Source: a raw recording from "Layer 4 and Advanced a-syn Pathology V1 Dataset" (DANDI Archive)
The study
Alpha-synuclein preformed fibrils, which seed Lewy-like aggregates, were injected into mouse primary visual cortex (V1), and neuronal calcium was imaged there in vivo: layer 4 at 3-6 months after injection, and Thy1-jRGECO1a mice at an advanced stage (11-13 months).

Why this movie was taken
It is one of many runs collected to follow V1 activity, here a spontaneous run in live Thy1-jRGECO1a mouse 1181, 13 months after injection. The file does not say whether this mouse received fibrils or was a control. Two-photon imaging of jRGECO1a, a red calcium indicator in excitatory neurons; it brightens when they fire and does not label aggregates. Left: fluorescence, fixed contrast. Right: same field, dF/F above each pixel's 30th percentile in this clip, 0% (black) to +46% (white); fine speckle is noise, embossed edges are tissue motion. Recorded at 10 Hz, 4 raw frames averaged per movie frame (0.4 s apart); the clip is 59.6 s, raw frames 1692-2291 of 3005. Frames were rigidly aligned and smoothed in time and space; bleaching was not corrected. Scale and depth not given; the view may be rotated or mirrored. The clip was not chosen for its content and may be uneventful.

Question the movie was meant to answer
Without a stated visual stimulus, does jRGECO1a fluorescence change in this field, and if so where, when and how strongly, as distinct from noise and motion?

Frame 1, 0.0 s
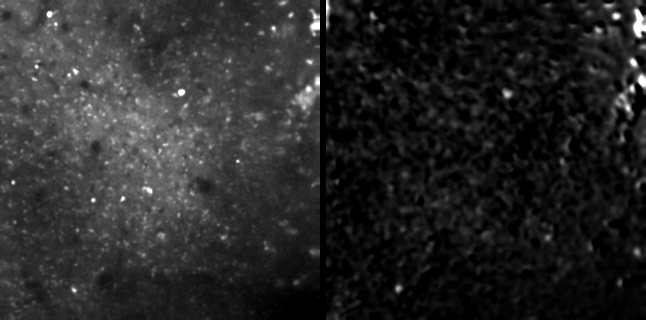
Excitatory neurons in V1 of a live mouse are being filmed through their own calcium. When a neuron fires, voltage-gated channels admit calcium, jRGECO1a binds it and brightens within tens of milliseconds, then fades as pumps and buffers clear it. In other Thy1-jRGECO1a mice, V1 neurons lost half of a visual response within about 0.11-0.18 s (PMC6181368), so a brief transient could be over in two movie frames. With no stated stimulus, any firing would come from recurrent cortical and thalamic input and from the animal's behavioural state. In other work, seeded alpha-synuclein raised spontaneous activity and synchrony in mouse somatosensory cortex (PMC8643497), but this mouse's treatment is unknown and aggregates are unlabelled, so the run can only test whether, where and how strongly calcium changes.

At this moment most of the tissue is near its baseline. The neuropil, a mesh of dendrites and axons, gives a diffuse glow full of fine puncta, interrupted by dark gaps that are probably unlabelled cell bodies or vessels. The brightest compact spots may be small processes or somata, or indicator trapped in lysosomes, as reported for jRGECO1a (PMC4846379); brightness alone does not mean firing. The brightest of them, near mid-field, reaches about 35% dF/F in its core, but its total light is only a few percent above average, so a small displacement is likelier than firing. The strongest dF/F, at one lateral edge, pairs bright patches with dark flanks around bright structures, which also fits displacement.

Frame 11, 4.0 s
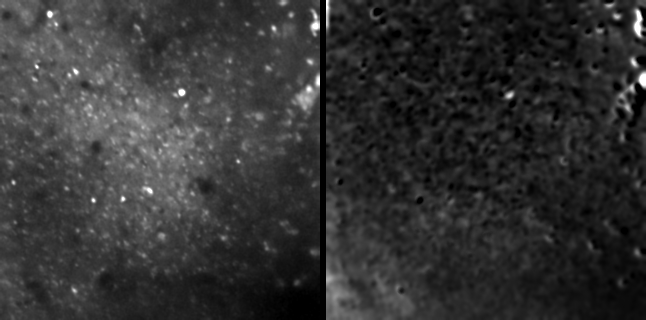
Between 3.2 and 4.0 s the neuropil across much of this field brightens together, by about 15-20% in one corner and only a few percent in the bright middle. A smooth rise that fills the spaces between puncta is what near-synchronous calcium entry into many dendrites and axons would produce, perhaps from a shared cortical or thalamic input or a change in arousal. No individual soma clearly stands out.

Movement is the main rival. From 1.2 to 3.2 s, puncta carry paired bright and dark edges, showing that the tissue had shifted sideways. From 3.6 to 4.0 s many puncta become dark pits and look slightly smeared; the typical punctum loses roughly a tenth of its contrast, most at 3.6 s, just before the glow peaks. The brain may therefore also have moved in depth. Movement and activation can coincide when a mouse stirs, and a fast decay will not separate them, because jRGECO1a in such mice can halve in under 0.2 s.

The mid-field spot stays raised throughout and is strongest during the sideways shift, so displacement now seems likelier than a single brief transient.

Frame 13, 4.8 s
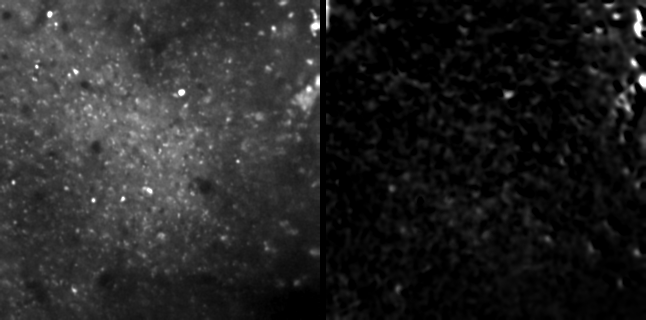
The neuropil returns almost to baseline within 0.8 s. Its diffuse glow is clearly weaker by 4.4 s, lingers longest in the corner where it was strongest, and is essentially gone by 4.8 s. If calcium caused the rise, dendrites and axons would have stopped admitting it and cleared it by pumping and buffering. With a half-decay of 0.11-0.18 s in Thy1-jRGECO1a mice (PMC6181368), a brief burst could fade this fast, so the speed of the loss favours neither activity nor movement.

The puncta say more. The dark pits mostly disappear along with the glow, and the puncta regain contrast. Fluorescence rising between puncta while most of them dim slightly, then both reversing, is what a brief shift in depth would produce. I therefore lean toward movement, perhaps with some real activation underneath; indicator in lysosomes responds poorly to calcium, so some pits could simply be unresponsive puncta in brightening tissue.

The mid-field spot stays raised, as do structures at the lateral edge, so neither follows the neuropil's time course. No soma shows a convincing transient.

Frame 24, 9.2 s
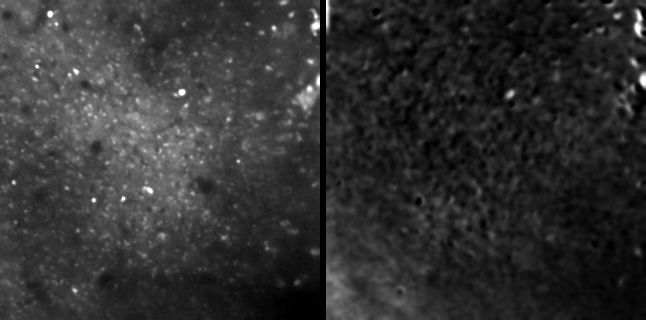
The neuropil brightens together a second time, between 8.4 and 9.2 s, after staying near baseline from 4.8 s. The glow is again diffuse and strongest in the same corner. A shared input reaching many dendrites and axons could do this, with more calcium entering where that input is denser. The corner, about a third as bright at rest as mid-field, still gains more fluorescence in absolute terms, so a low baseline inflating dF/F is not a sufficient explanation.

The quiet stretch helps separate the causes. From 5.6 to 8.4 s the puncta carry paired bright and dark edges whose direction changes by 7.2 s, so the tissue shifted sideways without any broad glow. Sideways movement alone therefore does not produce it. A tilt or shift in depth still could, but this time most puncta brighten slightly rather than dim, and dark centres are sparse. I now hold calcium and depth movement about equally likely.

The mid-field spot persists, strongest near 6.4 s, out of step with the neuropil. No soma shows a clear transient.

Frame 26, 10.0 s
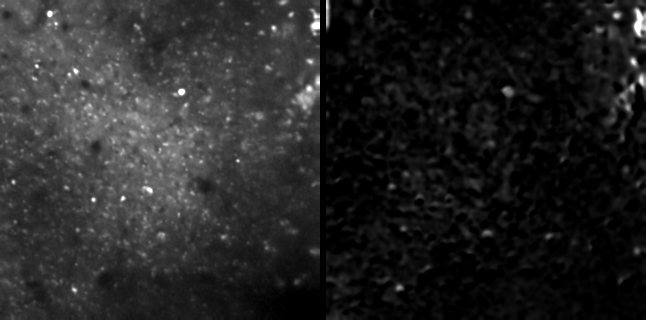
The neuropil loses its second glow within 0.8 s: it is dimmer everywhere by 9.6 s, lingers longest in the corner where it was strongest, and has gone by 10.0 s. Dendrites and axons that stopped admitting calcium could clear a weak, brief load this fast, and the repeated timing and layout would fit a recurring shared input.

The puncta give mixed evidence. One near the strong corner changes from a dark-centred ring to a bright cap and then a compact bright spot as the neuropil around it fades, brightening by about 5%, which calcium clearance alone should not do. Across the field, however, the typical punctum dims by about 3% as the glow goes, so there is no general return of puncta toward sharp focus. Bright caps beside dark pits show sideways displacement as well. I therefore keep movement and calcium about evenly balanced for this glow.

The mid-field spot persists, dimming at 9.6 s and broadening at 10.0 s, which also fits displacement. No soma shows a clear transient.

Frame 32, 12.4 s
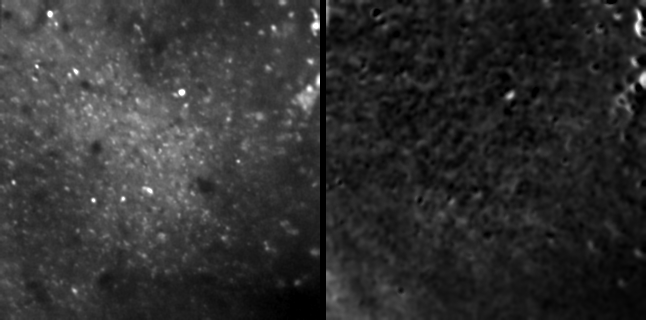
The neuropil begins a third shared rise, faint at 12.0 s and clear across the field by 12.4 s, again strongest in the same corner. Denser input to dendrites and axons there could admit more calcium each time. The shorter gap since the second glow than between the first two argues against a strict rhythm, but irregular bouts of input, arousal or body movement all remain possible.

The punctum near the strong corner opposes the neuropil. Bright from 10.0 s through 11.6 s, it fades by 12.0 s and has a dark centre at 12.4 s, just as the tissue around it brightens. The typical punctum elsewhere holds its brightness while losing contrast against the rising neuropil, so many pits are only relative. Movement in depth gains support near that corner, though unresponsive puncta in active neuropil could give part of the same pattern. The tissue also shifted sideways near 10.8 s, well before the glow.

The mid-field spot strengthens from 10.8 s during that shift and weakens slightly at 12.4 s, so displacement still fits. No soma shows a clear transient.

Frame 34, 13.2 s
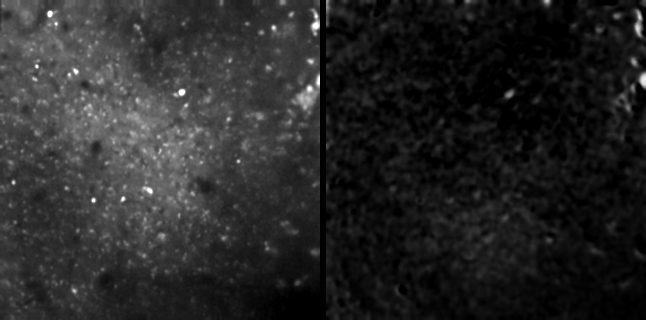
The neuropil loses most of its third glow within 0.8 s, but this time the fade is uneven. The corner where it was strongest still leads at 12.8 s and is near baseline by 13.2 s, while a weak, smooth patch remains below mid-field, nearer the centre than that corner. Dendrites and axons there may be clearing calcium more slowly or still receiving input. A local tilt, leaving that region slightly off its usual depth, could look the same, and the patch is faint.

The punctum near the strong corner stays dark, and its pit looks larger, as the surrounding glow goes. That breaks the strict opposition I had relied on, so this fade is not a simple return to the earlier focal depth. Many other pits do soften or vanish, so movement still contributes. I still favour movement, less firmly, with some shared calcium possible.

The mid-field spot dims at 12.8 s and is elongated at 13.2 s, consistent with displacement. No soma shows a clear transient.

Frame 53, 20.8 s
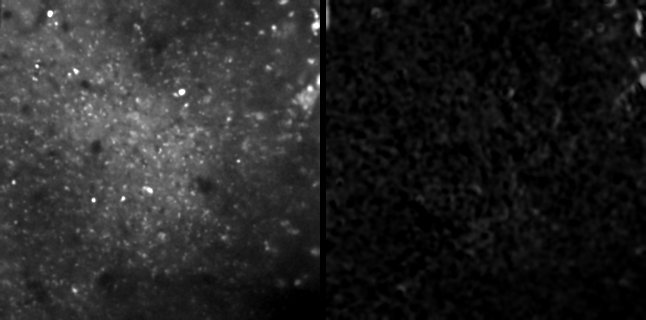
The neuropil settles near baseline, with no further corner-weighted glow from 14.4 to 20.8 s. The one shared change is a faint rise of about 1-2%, strongest near 20.4 s and mostly gone by 20.8 s. It is nearly even across the field and does not favour the usual corner, so it differs from the three glows. Dendrites and axons might share a very weak calcium load then, but a small change in focus or tissue position could do the same. Otherwise they probably carry no large, sustained load; sparse firing too weak for this signal remains possible. The patch left below mid-field turns grainy by 14.4 s and is essentially gone by 15.6 s. That slower fade could be prolonged calcium, but the patch is too faint to exclude tissue settling back in depth.

The tissue still shifts sideways: at 16.8 and 18.4 s, puncta carry bright edges beside dark ones, again without a broad glow. The mid-field spot, persistent until now, weakens by 15.6 s, nearly vanishes at 16.8 and 18.4 s, and returns at 19.6 s. Its changes accompany these shifts, strengthening displacement over sustained firing. No soma shows a clear transient.

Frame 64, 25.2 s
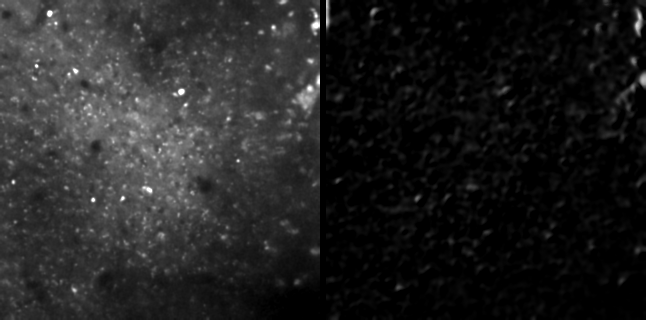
The neuropil stays near baseline throughout, so its dendrites and axons show no fourth shared calcium load at the moments examined. The faint grain across the field at 21.6 s is made of small bright and dark pairs rather than a smooth glow, and by 24.4 s these edges run in a different direction, as when the tissue shifts sideways along a new axis.

That change also alters the two strongest local signals, in opposite ways. The mid-field spot is compact and bright from 21.6 to 23.6 s, then weak and streak-like from 24.4 s. Over the same step, the lateral-edge structure regains a bright patch and a slanting, process-like line, seen faintly at 20.8 s. A dendrite filling with calcium could look like this, but the adjoining dark flank and the simultaneous change in edges elsewhere favour a bright structure displaced sideways. Weak firing could still be hidden beneath the motion. No soma shows a clear transient.

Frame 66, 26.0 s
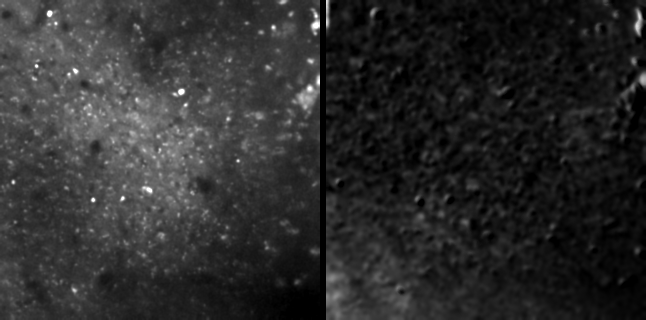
The neuropil begins a fourth shared brightening, faint at 25.6 s and clear by 26.0 s, again strongest in the same corner, where it gains about 15% and is patchy, and weaker across the rest of the field. Dendrites and axons receiving a common input could be admitting calcium, most where that input is denser. This rise comes after more than 12 s without a corner-weighted glow, so the recurrence is irregular, as with occasional bouts of arousal, input or body movement.

The tissue barely moves sideways as this glow rises. It had already slid to a new position by 24.4 s and stays there through 26.0 s, so the one-sided bright caps on the puncta mark a shift that came before the glow, not with it. Most puncta brighten slightly rather than dim and keep nearly all their contrast. The dark centres, including the one near the strong corner, are therefore mainly puncta that rise less than their surroundings, as poorly responsive indicator in lysosomes would. This glow lends little support to movement in depth, and I hold calcium and movement about equal.

The lateral-edge structure gains little and the mid-field spot does not rise with the neuropil; no soma shows a clear transient.

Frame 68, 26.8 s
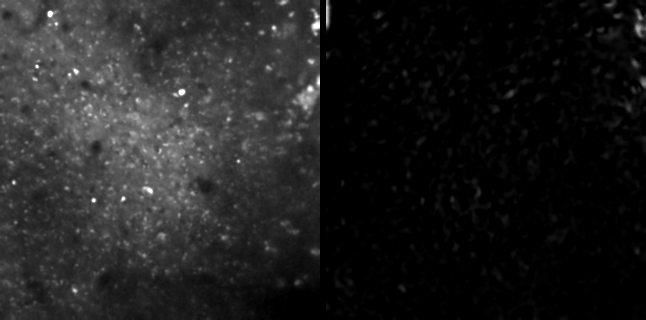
The neuropil loses its fourth glow within 0.8 s: it is weaker everywhere at 26.4 s, lingers faintly in the corner where it was strongest, and is gone by 26.8 s. Almost the whole field is then at or below its 30th-percentile level, about 1-4% lower than just before the glow. Dendrites and axons clearing calcium would return toward that floor; going below it could mean a brief lull in shared input, or tissue moving past its usual position.

The tissue does move during this fade: it slides sideways between 26.0 and 27.2 s, having held still while the glow rose. The caps and pits on the puncta soften and change with that slide. The puncta do not rebound, though. The one near the strong corner keeps nearly constant brightness as its surroundings fall, so it stands out again only by comparison, and the typical punctum dims by about 2% along with the glow. Movement therefore accompanies the end of this glow without explaining its rise, and calcium remains as likely.

The lateral-edge line breaks into fragments as its dark flank fades, consistent with displacement. No soma shows a clear transient.

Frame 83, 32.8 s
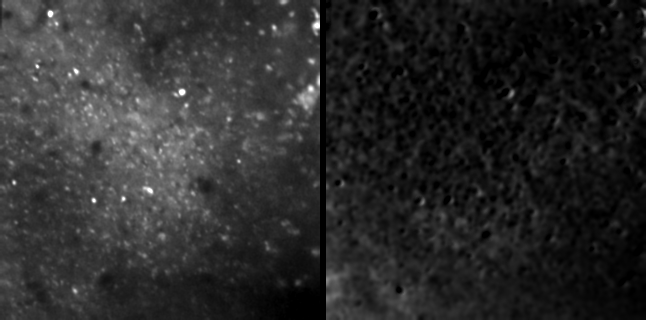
The neuropil brightens together a fifth time, between 32.0 and 32.8 s, again most in the same corner, after staying dark at every moment examined from 26.8 s. A shared input admitting calcium to many dendrites and axons remains possible, but here the puncta point to movement. The one near the strong corner, faintly bright for much of the quiet stretch, becomes a sharp dark pit, and many others become pits with bright caps on a common side while fluorescence looks smeared; about seven in ten dim outright and the typical punctum loses about a tenth of its contrast. Sideways displacement explains the caps; tissue slipping in depth would better explain puncta losing signal as their surroundings gain it. The mid-field spot returns with a dark flank as the lateral-edge patch weakens sharply, so these two also follow the shift.

The low level at 26.8 s had two parts. A dip of roughly 1% below the later level recovered in most regions by about 28.4 s, and beneath it the floor stayed about 1% lower than before the fourth glow; slow bleaching may contribute. No soma shows a clear transient.

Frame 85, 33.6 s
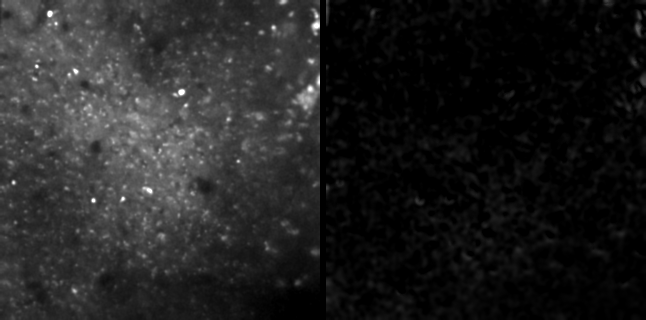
The neuropil loses its fifth glow within 0.8 s. The glow weakens first and most obviously in the corner where it was strongest, is still diffuse across much of the field at 33.2 s, and has largely gone by 33.6 s, leaving a faint, grainy patch below mid-field. A similar patch outlasted the third glow, so dendrites and axons there may clear calcium slightly later, or that tissue may settle back in depth later.

The puncta lag the glow rather than mirror it. The one near the strong corner is dimmest at 33.2 s, when the glow is already falling, and is still about a tenth below its usual brightness at 33.6 s. The typical punctum is as low in contrast at 33.2 s as at the peak, and has mostly recovered by 33.6 s. Tissue that slipped in depth and returned slightly late would do this, but the glow does not simply track it. Caps on other puncta shrink and swing to a new side, and the lateral-edge patches return as the mid-field spot fades, so the tissue is also shifting sideways. Movement stays favoured for this glow, with modest shared calcium possible. No soma shows a clear transient.

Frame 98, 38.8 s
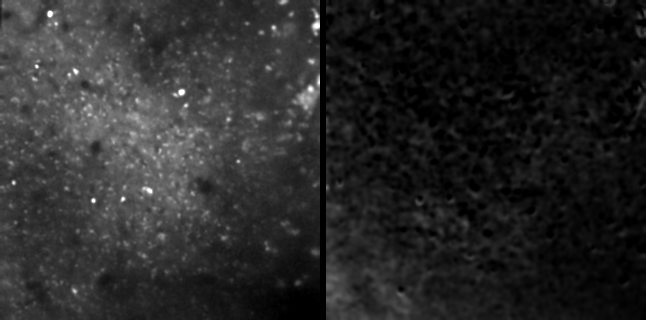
The neuropil brightens together a sixth time, between 38.0 and 38.8 s. The glow is smooth and strongest in the same corner, about 6 s after the fifth. Dendrites and axons there could again be admitting the most calcium from a shared input, and the puncta no longer oppose it cleanly. The one near the strong corner, a compact bright spot at 36.0 s, has already lost much of its brightness by 37.2 s, before any glow, and even regains a little at the peak, when its dark pit is relative to brighter surroundings. Other puncta hold nearly constant brightness while losing about 5% of their contrast, and carry caps along one side, so a sideways shift and perhaps a small slip in depth accompany the glow.

The quiet stretch from 34.4 to 38.0 s again separates the two. Puncta brighten and stretch around 36.0 to 37.2 s, and the lateral-edge patch fades by 37.2 s, with no broad glow. The punctum that stayed dim at 33.6 s recovered by 36.0 s, a return much slower than that of the glow it accompanied. Movement is only modestly favoured, with some shared calcium possible. No soma shows a clear transient.

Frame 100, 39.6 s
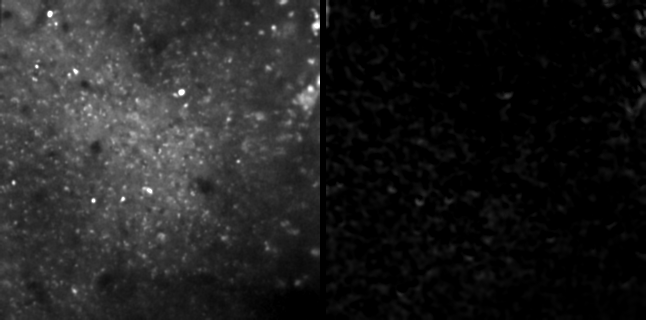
The neuropil loses its sixth glow within 0.8 s, as it did the earlier ones. The glow is already weak across the field at 39.2 s, lingers in the corner where it was strongest, and has gone by 39.6 s. Dendrites and axons clearing a small, brief calcium load could fade this fast, and so could tissue settling back in depth.

The tissue stays shifted sideways while this happens. Several puncta keep bright caps on the same side at all three moments, and the lateral-edge patch and its slanting line strengthen as the glow fades. The glow therefore ends without the sideways shift reversing, which leaves depth or calcium to explain it. The punctum near the strong corner is still a pit at 39.2 s and merges into the dark background by 39.6 s without a clear rebound, as after the fifth glow, so it does not separate the two. Movement in depth stays only modestly favoured. No soma shows a clear transient.

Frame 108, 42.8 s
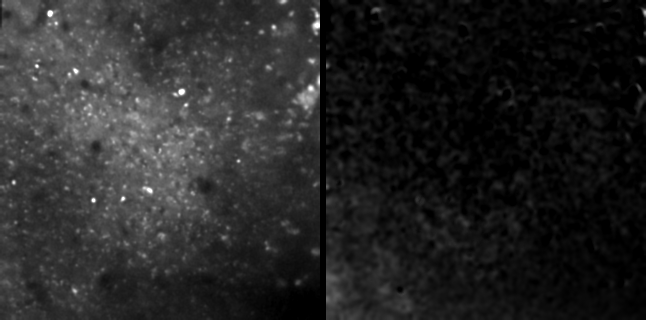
The neuropil brightens together a seventh time, about 4 s after the sixth glow. A weak, grainy rise of roughly 1-2% spreads across the field from 40.4 to 41.2 s; the usual corner then climbs steeply between 42.0 and 42.8 s, while much of the field away from it hardly changes. Dendrites and axons in that corner could be admitting calcium from an input that reaches the rest only weakly.

The puncta change before the glow rather than with it. The one near the strong corner shows a small bright cap through 41.6 s and is a dark pit by 42.4 s, and others lose one-sided caps to become ring-like, dark-centred spots. Typical punctum contrast is lowest at 42.0 s, when the corner has barely begun to rise, and is nearly restored at 42.8 s, when the corner is brightest. A slip in depth probably occurred, but it is largely over as the glow peaks, so it does not explain the corner's brightening well. A tilt confined to the corner, or calcium, remains possible, and movement is no longer favoured for this glow. The mid-field spot fades to a faint ring, and no soma shows a clear transient.

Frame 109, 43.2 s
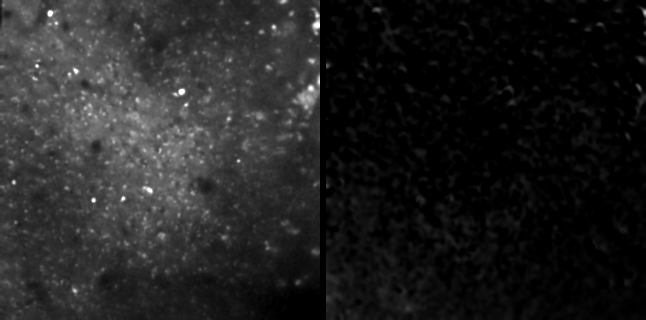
The neuropil is losing its seventh glow. The usual corner, still brightening at 42.8 s, loses more than half its gain within 0.4 s, while weak grain persists there and below mid-field and the opposite side is almost back to its floor. Dendrites and axons clearing a small calcium load could do this: jRGECO1a in Thy1 mice halved in about 0.11-0.18 s after a visual response (PMC6181368), so the drop is not too fast for calcium. Tissue settling back in depth could be as quick, so speed does not choose between them.

The puncta also change with the fade. The one near the strong corner loses its sharp pit and gains a thin bright edge, and a ring-like punctum nearer the centre becomes a bright arc over a dark flank. Other puncta regain one-sided caps, so their edges still record a sideways displacement as the glow goes. Their contrast had already recovered by 42.8 s and does not change further, so this fade is not matched by a return to focus. The cause stays open between shared calcium and movement. No soma shows a clear transient.

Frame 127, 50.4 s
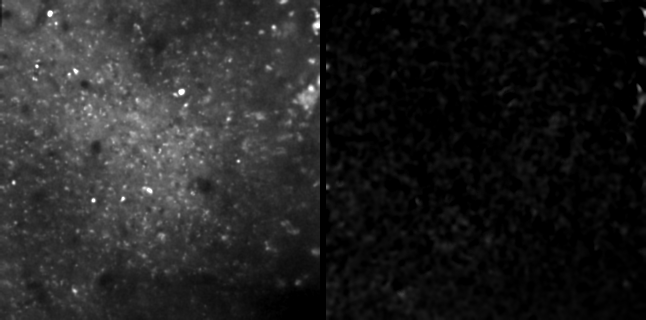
The neuropil clears the last of its seventh glow by 43.6 s and shows no strong shared rise through 49.2 s, so its dendrites and axons probably carry no large, sustained calcium load. A patch does appear below mid-field from 47.2 to 48.4 s. It is slanted bright and dark edges on a real gain of about 2%, while the opposite side of the field loses about 1%, and puncta throughout lose about 7% of their contrast. Opposite changes on two sides with blurred puncta fit tissue tilting in depth, along with a sideways slide, better than calcium filling the neuropil.

This episode shows what such movement can look like here: it lasts more than a second and leaves the usual corner nearly unchanged, unlike the glows. One punctum in the same region supports it: compact at 44.4 s, a crescent by 46.8 to 48.0 s, compact again at 49.2 s and faint at 50.4 s. The lateral-edge structure also changes shape, as a bright object shifting would.

At 50.4 s a weaker, smoother grain spreads over much of the field, including below mid-field. It could be the start of another shared calcium rise or a slight slip in depth, but it is barely above noise. No soma shows a clear transient.

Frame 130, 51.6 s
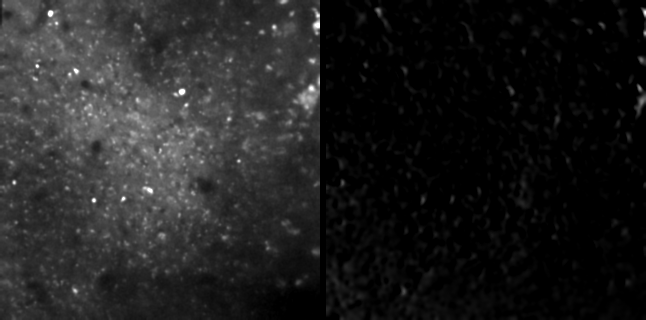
The neuropil brightens together an eighth time, weakly, so the faint grain at 50.4 s was probably its start. The glow is clear across the field at 50.8 s, strongest in the usual corner at about 10%; at 51.2 s it holds there while fading toward the opposite side, and by 51.6 s only a faint residue remains in the corner. Dendrites and axons with denser input could hold a small calcium load longer. The corner's fast loss does not decide the cause, because jRGECO1a can halve in under 0.2 s in such mice.

The puncta do not oppose this glow. Nearly nine in ten brighten slightly at 50.8 s, though by less than the corner, so the dark-centred rings are relative. One below mid-field, faintly bright at 50.4 s, becomes such a ring at 50.8 s, a crescent at 51.2 s and a compact bright streak at 51.6 s. Puncta lose brightness and contrast only from 51.2 s, as the glow ends, and many then form streaks of similar slant while the tissue slides sideways. Movement follows this glow more than it leads it, which leaves shared calcium at least as likely. The lateral-edge patch persists throughout, and no soma shows a clear transient.

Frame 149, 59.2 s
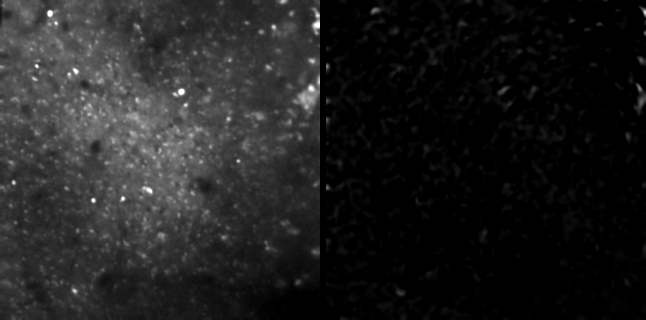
The neuropil brightens together a ninth time, between 55.2 and 56.0 s. The glow appears in the usual corner at 55.6 s, spreads diffusely across the field by 56.0 s, is already fading at 56.4 s and has gone by 56.8 s. The corner gains about 14-16%, more than in the two glows before it, and most of the rest 2-5%. It has the layout and brevity of the earlier glows, about 5 s after the last one, as a recurring shared input to dendrites and axons could produce.

The puncta give this glow no clear mark of a slip in depth. Four in five brighten slightly at 56.0 s and their contrast is unchanged; the dark-centred ones, such as the one near the strong corner, simply rise less than the tissue around them. The tissue does slide a little sideways as the glow peaks, so movement is not excluded.

Before it, a weak grain at 53.6 to 54.0 s spreads over much of the field without favouring the corner and breaks into parallel slanted edges by 55.2 s, which sliding tissue explains better than a shared input. The brightest compact punctum gains slanted streaks at 54.0, 55.2, 58.0 and 59.2 s, alongside similar edges elsewhere, which also fits displacement. The lateral-edge patch persists. No soma shows a clear transient.

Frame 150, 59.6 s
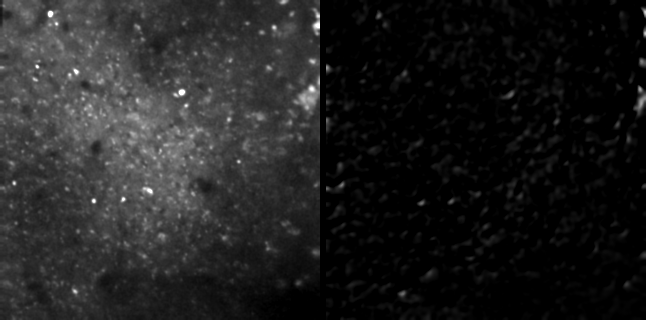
The neuropil brightens only slightly as the clip ends, and the gain is probably tissue sliding rather than a new shared calcium load. Between 59.2 and 59.6 s its weak grain strengthens across much of the field, but as short, similarly slanted edges with dark gaps, not the smooth glow expected if many dendrites and axons admitted calcium together; the mean fluorescence hardly changes while the tissue makes a clear sideways jump. The brightest punctum agrees: its slanted streak becomes a crescent along one margin beside a dark core, as a bright object displaced in a new direction would look. The lateral-edge patch strengthens modestly without spreading along a process, so it too fits displacement.

The eighth glow also began as faint, though smoother, grain, so an early or weak shared rise cannot be excluded; the recording excerpt stops before a tenth could declare itself. No soma shows a clear transient, which leaves the overall reading unchanged: nine brief shared glows, with shared neuropil calcium and movement both possible causes.

